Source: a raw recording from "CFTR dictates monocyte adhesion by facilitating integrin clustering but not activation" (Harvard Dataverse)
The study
The authors ask how the chloride channel CFTR, mutated in cystic fibrosis, affects monocyte adhesion through integrins. In this assay, monocytes are perfused through a flow chamber, described in the paper as coated with P-selectin and ICAM-1, with or without the chemokine CCL2 and with 0, 10 or 50 µM CFTR inhibitor.

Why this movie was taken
It is one of many fields recorded over three experiment days to compare these conditions. This field (15 September 2022) has no inhibitor and, inferred from the folder label, no CCL2. 'Adherence' is the assay name, not a description of each cell. Greyscale is transmitted light with DIC-like relief; there is no fluorescence and integrins are not labelled. Dark bands at top and bottom appear to be the channel walls. Flow is inferred to run right to left. There are 30 raw frames, 0.1 s apart (inferred rate), covering 0 to 2.9 s, 512 x 512 px at about 0.97 µm per pixel (inferred), without registration or shading correction. Monocyte source, shear stress and time since perfusion began are unknown; cell density differs between fields.

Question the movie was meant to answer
Without chemokine or inhibitor, how do individual monocytes behave under flow over about 3 s: which, if any, stay in place, and which, if any, move, and how?

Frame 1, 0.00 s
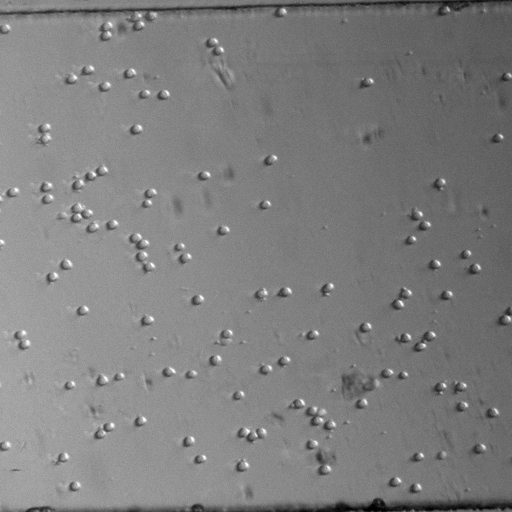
These monocytes are being tested on a stripped-down vessel wall: a surface coated with P-selectin and ICAM-1, swept by flow. From other work, P-selectin binds PSGL-1 on monocyte microvilli through bonds that form and break quickly, so a cell held this way rolls slowly or pauses. Firm arrest needs integrins such as LFA-1 and Mac-1 to switch to high-affinity forms that grip ICAM-1. Chemokines like CCL2 normally trigger that switch through G-protein signalling, and the study asks how CFTR bears on it. With neither CCL2 nor inhibitor here, this field shows baseline behaviour, where selectin tethering might dominate, although selectin engagement or prior activation could also prime some integrins.

Roughly a hundred monocytes already lie at the focal plane of the surface, scattered singly and in pairs or small clusters. Nearly all are compact and round, about 10 µm across, with no obvious spreading or polarised crawling shape. Small bumps on some could be protrusions or attached debris. The clusters may reflect cells captured by already bound neighbours, or chance. Roundness fits rolling, recent arrest or mere settling, so one frame cannot separate them; displacement along the flow over the next 3 s can.

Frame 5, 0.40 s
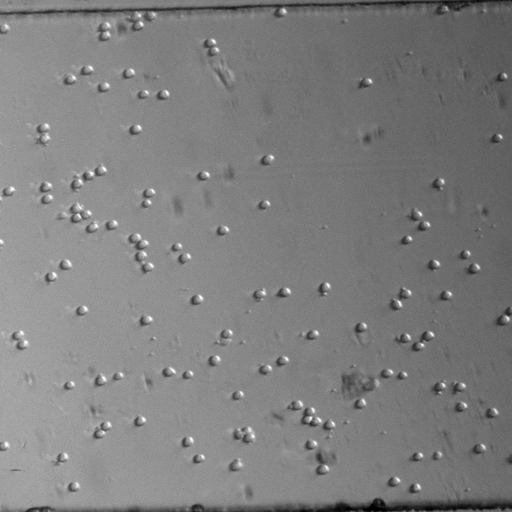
Most of these monocytes are rolling or creeping rather than arrested. Surface specks stay fixed while many cells shift about 0.5 to 2 µm downstream in 0.4 s, a few µm/s, and some advance 4 to 7 µm. Several cells show no clear displacement, but 0.4 s cannot tell arrest from a pause. Faint streaks, probably cells carried freely in the flow, suggest speeds on the order of millimetres per second, so even the faster cells near the surface are strongly braked. Short-lived P-selectin–PSGL-1 bonds, replaced at the leading side as trailing ones break, would explain this uneven slow motion; weak integrin contacts could add drag.

Neighbours also steer movement. In one cluster, a monocyte passes between two others, travelling about 16 µm before slowing on their downstream side. In a trio, the upstream cell rides past its middle neighbour and ends up beside it. Probably flow pushes these poorly tethered cells over neighbours, with brief cell–cell contact, though collision alone could suffice.

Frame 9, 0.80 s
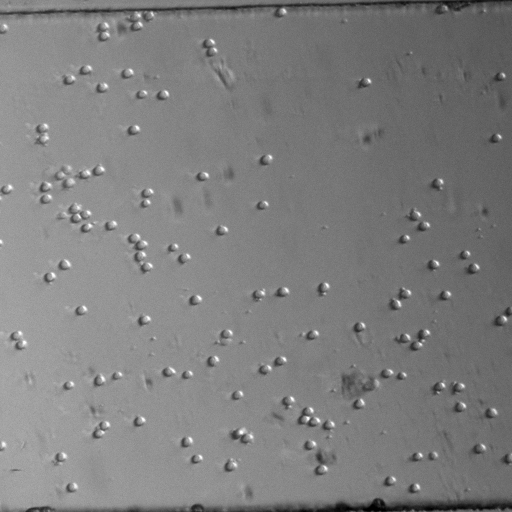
Slow rolling continues, and two cells now join it straight from the free flow. Two streaks running side by side, at about 2 mm/s since 0.3 s, end at a small cluster at 0.5 s; by 0.6 s two slightly blurred cells sit on its downstream side and remain there, while a resident cell is displaced about 8 µm. Their path leads onto existing cells rather than bare surface, so collision and cell–cell tethering probably slowed them. L-selectin–PSGL-1 bonds support such secondary tethering of monocytes elsewhere (PMC6527602), though nothing here reports those bonds.

The rolling itself is uneven. Most monocytes creep about 0.5 to 1.5 µm downstream in 0.4 s, roughly 2 µm/s, while several advance 4 to 6 µm and others show no measurable displacement. Beside another small cluster, a knobbed cell barely moves at first, then jumps roughly 7 µm within 0.1 s and holds its new position. Its knob changes orientation, so it probably turned over as load-bearing bonds failed, then was caught by fresh selectin bonds, though flow around its neighbours could have contributed. In a tight trio, one monocyte also rides onto its neighbour.

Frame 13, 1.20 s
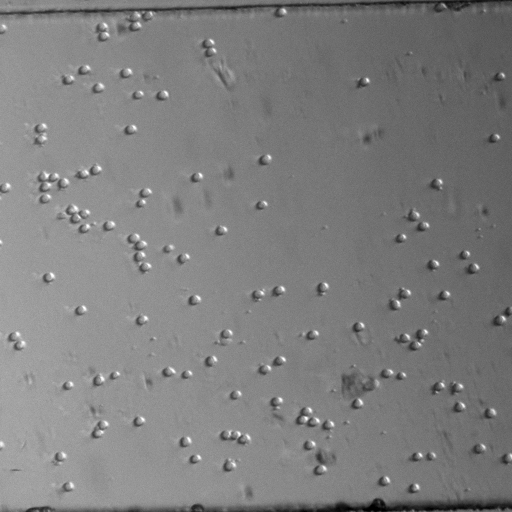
Release and recapture now stand out against the slow rolling, as expected when few short-lived bonds hold each monocyte. One lone cell blurs near 1.0 s and is gone by 1.1 s, presumably back in the flow after its last tethers failed. The knobbed cell that slipped at about 0.7 s creeps only about 1 µm, then slips again, roughly 10 µm over 0.2 s. It is blurred mid-slip but sharp again at 1.2 s, so new P-selectin bonds probably braked it. Two slips in half a second suggest it is held by very few bonds at a time.

At the crowded cluster, the two blurred newcomers jump about 12 to 15 µm within 0.1 s, then sharpen and stop beside cells farther downstream; the resident they displaced follows by about 5 µm. They were probably perched above the surface and have now reached it, though cell–cell contact may also hold them. In the tight trio, the riding monocyte finishes crossing its neighbour and slows sharply on the far side.

Most others creep about 0.5 to 2 µm, and several barely move. Integrin arrest could explain those, but so could slow selectin rolling.

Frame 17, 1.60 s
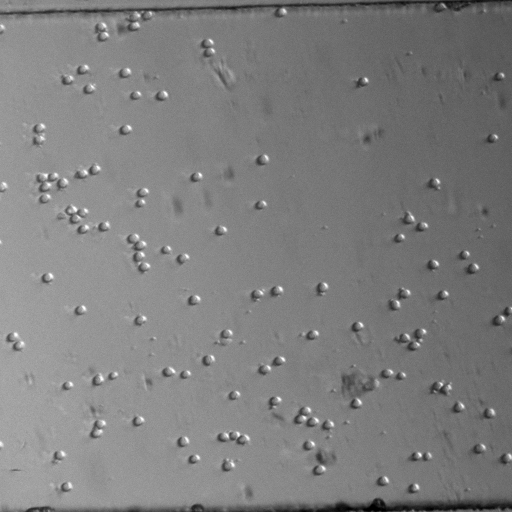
Stop-and-go rolling continues, and collisions now narrow the gaps between neighbours. In one knobbed pair, the upstream monocyte first creeps about 2 µm, then slips about 7 µm between 1.3 and 1.4 s, blurring as it goes. It brakes within the next 0.1 s against its downstream partner, which has itself crept only 1 to 2 µm. The slip probably began when load-bearing selectin bonds failed. Contact with the slower cell, fresh tethers or both could have stopped it. In a second pair, the upstream cell gains about 4 µm on a nearly still neighbour, so differences in speed could by themselves build clusters.

Elsewhere, a lone cell advances about 9 µm in uneven steps, and a few others about 5 µm. One of these swings its knobs toward a new orientation, favouring rolling over sliding.

Several round cells show no measurable displacement. They could be integrin-held, but strong selectin tethering or a long pause would look the same. I see no clear detachment in this interval.

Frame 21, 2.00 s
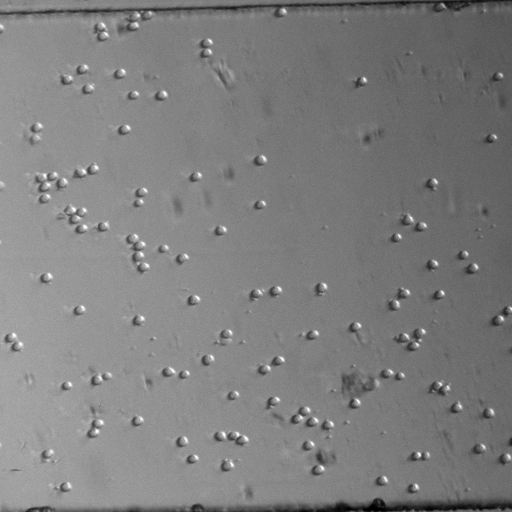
Slip and recapture continue against the background of slow rolling, and this interval catches one cycle almost whole. A lone knobbed monocyte near the channel edge creeps about 1 µm, then advances roughly 10 µm between 1.7 and 1.9 s. It blurs strongly at 1.8 s, is sharp again by 1.9 s, and then creeps another 1 µm. The blur suggests it briefly tumbled or lifted as its last load-bearing tethers failed. Because no neighbour stood in its path, new bonds to the surface, most likely P-selectin–PSGL-1, probably stopped it.

Faster and slower rollers are still converging: a small monocyte advances about 5 µm in modest steps and nearly reaches a partner that moves 1 to 1.5 µm. In another pair, the lower cell has just blurred at 2.0 s, perhaps as a slip begins.

Most others creep about 0.5 to 1.5 µm. A minority show no measurable shift, so they remain candidates for integrin arrest, though 0.4 s of stillness does not establish it.

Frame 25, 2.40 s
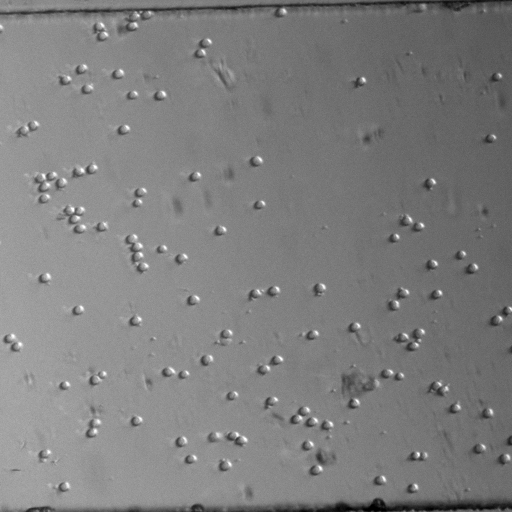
Slips keep punctuating the slow rolling, and they both build and loosen clusters. The lower cell of the pair that blurred at 2.0 s did slip: within 0.1 s it moves about 9 µm downstream and about 7 µm across the flow, swinging in against its neighbour's downstream side. It then sharpens and creeps only 1 to 2 µm more. The sideways swing suggests that contact with the neighbour, by tethering or local flow, helped to stop it; renewed P-selectin–PSGL-1 bonds probably contributed.

The small monocyte closing on its partner touches it by 2.1 s, then keeps nearly constant spacing. It now advances at the partner's pace, so the slower cell acts as a brake, with or without cell–cell adhesion. Conversely, the downstream cell of a trio pulls away by about 4 µm in the last 0.1 s and blurs, so these clusters are not firmly bonded.

Most others creep about 0.5 to 1.5 µm. A few round cells show no measurable shift; integrin arrest remains possible for them, but a selectin-mediated pause is not excluded.

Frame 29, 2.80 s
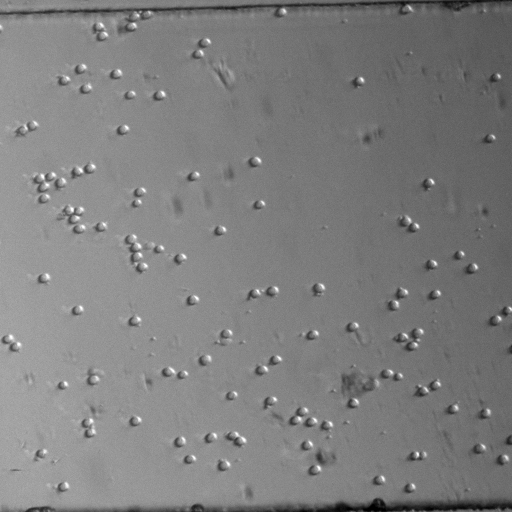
Weakly held monocytes can detach and meet other cells downstream, and this interval probably shows both steps. A lone cell near a small pair blurs slightly at 2.5 s and is gone by 2.6 s. Faint streaks then run end to end downstream from its position, at about 1.1 mm/s, and at 2.8 s a blurred cell appears beside a column of rolling cells roughly 240 µm away. The timing fits one monocyte losing its last tethers, entering the flow and being checked by collision or cell–cell tethering. A faint streak already leads on beyond the column at 2.8 s, so the contact was probably only momentary.

In a knobbed pair, the upstream cell smears past its neighbour and stops on the far side by 2.6 s, about 19 µm along, then creeps only 1 to 2 µm. The cell that was leaving its trio is sharp again after about 3 µm, so it too was braked, most likely by renewed selectin bonds. At 2.8 s the small monocyte that had been pacing its slower partner smears, breaking from that contact.

Most others creep about 0.5 to 1.5 µm. A few remain still, so integrin arrest is possible but unproven.

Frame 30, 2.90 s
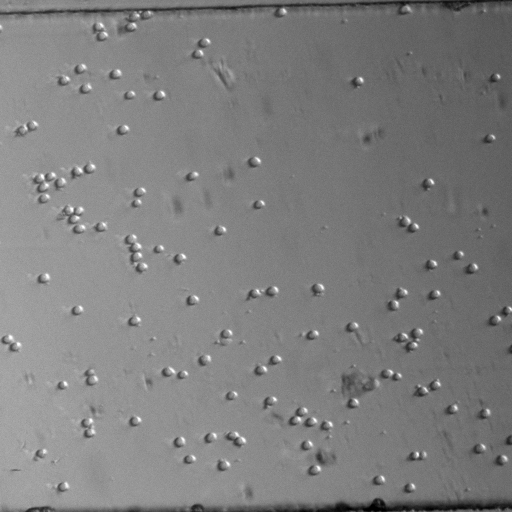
Capture at a cluster can fail within a fraction of a second: the blurred monocyte beside the rolling column is gone 0.1 s later, while the column's cells keep their places. A faint streak now continues downstream in line with the one that had already passed the column at 2.8 s, so the cell very probably went straight back into the flow. Any contact was too brief or weak to hold it.

The small monocyte that had kept pace with its slower partner until 2.7 s, and was smeared at 2.8 s, is sharper again about 8 µm beyond its 2.7 s position, level with or slightly ahead of that partner. The partner therefore slowed it without holding it; renewed selectin bonds, neighbour contact or both probably braked it afterwards. The quickest monocytes move about 1.5 µm in this single step, while most others shift less than 0.5 µm.

Over 2.9 s, then, most monocytes roll slowly, punctuated by slips and occasional losses, as expected for selectin-dominated tethering. A few stay put, but without integrin labelling or blocking, this movie cannot show whether ICAM-1 holds them.

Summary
Monocytes here are held on a flow-swept P-selectin/ICAM-1 surface and mostly roll slowly without arresting. Known selectin biology explains this well: P-selectin–PSGL-1 bonds break at the trailing side and reform ahead, braking the cell without stopping it. Integrins may add drag even without chemokine: in human neutrophils on P-selectin under flow, β2 integrins near ligated PSGL-1 extend within a second (PMC9692129). From 0 to 2.9 s, roughly a hundred round, unspread cells mostly crept at about 2–3 µm/s, against streaks in the free flow at about 1–3 mm/s.

Slips of about 7–19 µm interrupted the rolling, for example at about 0.7, 1.0–1.2, 1.3–1.4, 1.7–1.9 and 2.1 s, and by 2.6 s. Each ended within a few tenths of a second, probably through new selectin bonds, neighbour contact or both. Lone cells vanished by 1.1 and 2.6 s, probably into the flow. Two cells streaming in side by side stopped at a cluster by 0.6 s, jumped downstream between 0.8 and 0.9 s and stayed to the end, whereas a visitor at 2.8 s was lost by 2.9 s. No cell visibly spread or polarised.

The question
The movie answers this largely. How the cells move is clear: over 2.9 s, about four in five tracked cells travel 3–16 µm (median about 8 µm), by slow rolling with occasional slips, and a few go farther or detach. Four cells keep their places within about 0.2 µm throughout, and two more creep only 0.3 and 0.7 µm. They form a distinct minority: the next slowest cell travels about 2.5 µm, and no fully tracked roller moves less than about 0.4 µm in any 1 s, so an ordinary pause between rolling steps is an unlikely explanation.

Why they stay is not answered. Integrin–ICAM-1 binding, dense selectin bonds or mechanical lodging would look alike, and 2.9 s is short for defining firm arrest. Counted the same way (net shift below 0.5 µm), still cells are 4 of 73 here, 7 of 82 in a replicate field without CCL2, and 33 of 148 in one CCL2 field. That direction fits chemokine-triggered arrest, but single fields with unmatched density and unverified flow cannot establish it, and CFTR's role is not addressed here.

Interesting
1. Still cells sit among rolling ones, and several lie beside fixed debris or the channel wall. Cells may differ in integrin or PSGL-1 state, or the surface may be uneven. I am confident of the stillness, but not of the cause. Blocking LFA-1 and Mac-1, omitting ICAM-1 and mapping the coating would separate these.

2. Monocytes brake, bypass and collect beside neighbours. Most free-flowing streaks cross the field without stopping, and the one clear lasting capture, of two cells together, happened at a cluster rather than on bare surface. Captured cells may recruit others through L-selectin–PSGL-1, as reported for human monocytes (PMC6527602), though collision could suffice. I am confident of the encounters, but unsure of adhesion. L-selectin blockade and lower cell density, compared with randomised encounter simulations, would test it.

3. Knobbed cells feature in several slips, and some knobs change orientation, which supports turning. One knobbed cell slipped twice within half a second, and the upstream cell of a knobbed pair slipped twice about a second apart. The knobs could be blebs, debris or bound platelets, and could disturb rolling. I am fairly sure of reorientation in some cells; a link to slipping is uncounted and speculative. CD41 and membrane labelling, with blinded tracking of knobbed and smooth cells, would test it.

